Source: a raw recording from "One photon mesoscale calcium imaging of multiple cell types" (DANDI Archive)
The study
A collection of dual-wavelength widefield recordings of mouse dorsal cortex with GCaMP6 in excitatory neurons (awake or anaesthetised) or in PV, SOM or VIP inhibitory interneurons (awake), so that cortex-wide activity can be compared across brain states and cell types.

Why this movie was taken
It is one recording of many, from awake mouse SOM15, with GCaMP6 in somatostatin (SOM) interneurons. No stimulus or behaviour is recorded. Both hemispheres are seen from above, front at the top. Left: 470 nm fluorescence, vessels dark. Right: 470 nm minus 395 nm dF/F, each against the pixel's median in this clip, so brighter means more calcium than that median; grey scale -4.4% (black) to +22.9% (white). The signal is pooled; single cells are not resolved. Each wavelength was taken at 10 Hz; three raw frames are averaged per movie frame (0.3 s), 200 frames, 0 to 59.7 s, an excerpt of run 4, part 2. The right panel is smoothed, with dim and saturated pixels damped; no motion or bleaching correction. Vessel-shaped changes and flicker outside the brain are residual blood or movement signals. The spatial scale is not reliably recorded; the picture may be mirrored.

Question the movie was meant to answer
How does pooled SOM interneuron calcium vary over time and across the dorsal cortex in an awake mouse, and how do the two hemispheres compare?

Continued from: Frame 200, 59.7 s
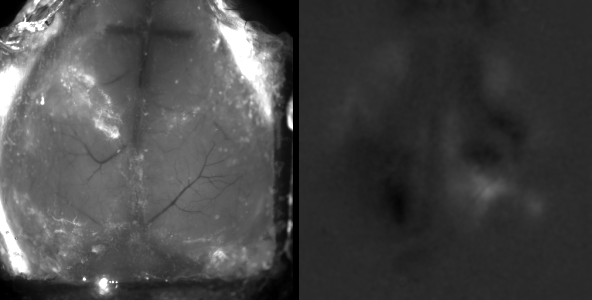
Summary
SOM interneurons inhibit pyramidal dendrites and are driven by local pyramidal cells, VIP inhibition and neuromodulators. Their pooled calcium therefore probably reflects both local circuit activity and behavioural state. Here the population switched among recurring regional patterns. Paired somatosensory-parietal cores and medial bands were active at 0 s, peaked near 2.7 to 3.0 s, and collapsed together by 6.0 s into a cortex-wide low at 8.4 s. Anterolateral bands, probably motor and orofacial cortex, rose at 13.8 and 21.9 s while the cores stayed mostly low. Activity moved from frontal to posterior cortex by 26.7 s, then the cores surged from 28.2 s, peaking near 30 and 32 s, and again near 35.5 s just after paired frontal foci. They contracted by 36.9 s and switched off together by 38.1 s. After another low, the anterolateral bands returned, strongest near 48.3 s. Posterior recruitment followed by 50.4 s. Frontal, core and posterior networks joined at 56.7 to 57.9 s, then separated, leaving a one-sided posterior focus at 59.7 s.

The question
The movie answers this partly. Pooled SOM calcium varies over seconds, as regional surges separated by broad lows rather than as one global signal: the map at 30.9 s closely resembles that at 0 s (spatial correlation 0.97), whereas 22.5 s shows anterolateral bands with low cores. The hemispheres usually share timing (correlation 0.97 for the cores, 0.96 for frontal foci, 0.82 for posteromedial cortex), including the joint offsets at 6.0 and 38.1 s, but differ in strength and, by fractions of a second, in duration (2.7 to 3.3 s, 29.7 to 30.0 s). Posterior activity can be one-sided (54.0 and 59.7 s), without a consistent dominant side. The broad lows at 8.4 and 40.5 s are mainly GCaMP6 fluorescence, but the core lows around 21 to 26 s and at 59.7 s depend on the blood-volume reference, and the cores lie below zero for more than half the clip, so a low is not proof of inhibition. Unrecorded behaviour, display saturation in the large-vein core, damped bright tissue and the clip-median baseline prevent firm conclusions about cause, absolute activity or true asymmetry.

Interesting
1. The cores and anterolateral cortex vary largely independently: bands occur with low cores (22.5 and 48.3 s), cores surge without bands (30.9 s), both join at 57.9 s and both are low at 8.4 s. Their overall correlation is near zero, from about -0.2 to 0, so steady opposition is not supported. They may belong to separate movement-related networks; in visual cortex, SOM responses to running depend on context (PMC5030095). I am fairly confident of the pattern, not its cause. Longer recordings with face and limb video, plus VIP silencing, could test movement and disinhibition.

2. Posterior recruitment is sometimes strongly lateralised, with a matching horseshoe shape in the small-vein hemisphere at 54.0, 56.7 and 57.9 s. It may mark a local circuit that can act without its callosal partner. The blood-volume reference dims there afterwards, as hyperaemia would; SOM activation alone can raise local blood volume in mice (PMC7174996). That subtraction inflates the later shapes, so confidence is moderate for 54.0 s and lower for 57.9 s. Mapping visual and retrosplenial areas, tracking eyes and whiskers, and silencing callosal input could test this.

3. Core centres fade before their margins at 6.0 and 38.1 s. The reference is about equal in centre and margin at both times, so delayed blood volume is a weak explanation and drive may persist at the edges. Confidence in a neural cause is moderate. GCaMP-free reporter controls with multiwavelength haemodynamic correction, then two-photon imaging of SOM cells, could separate these.

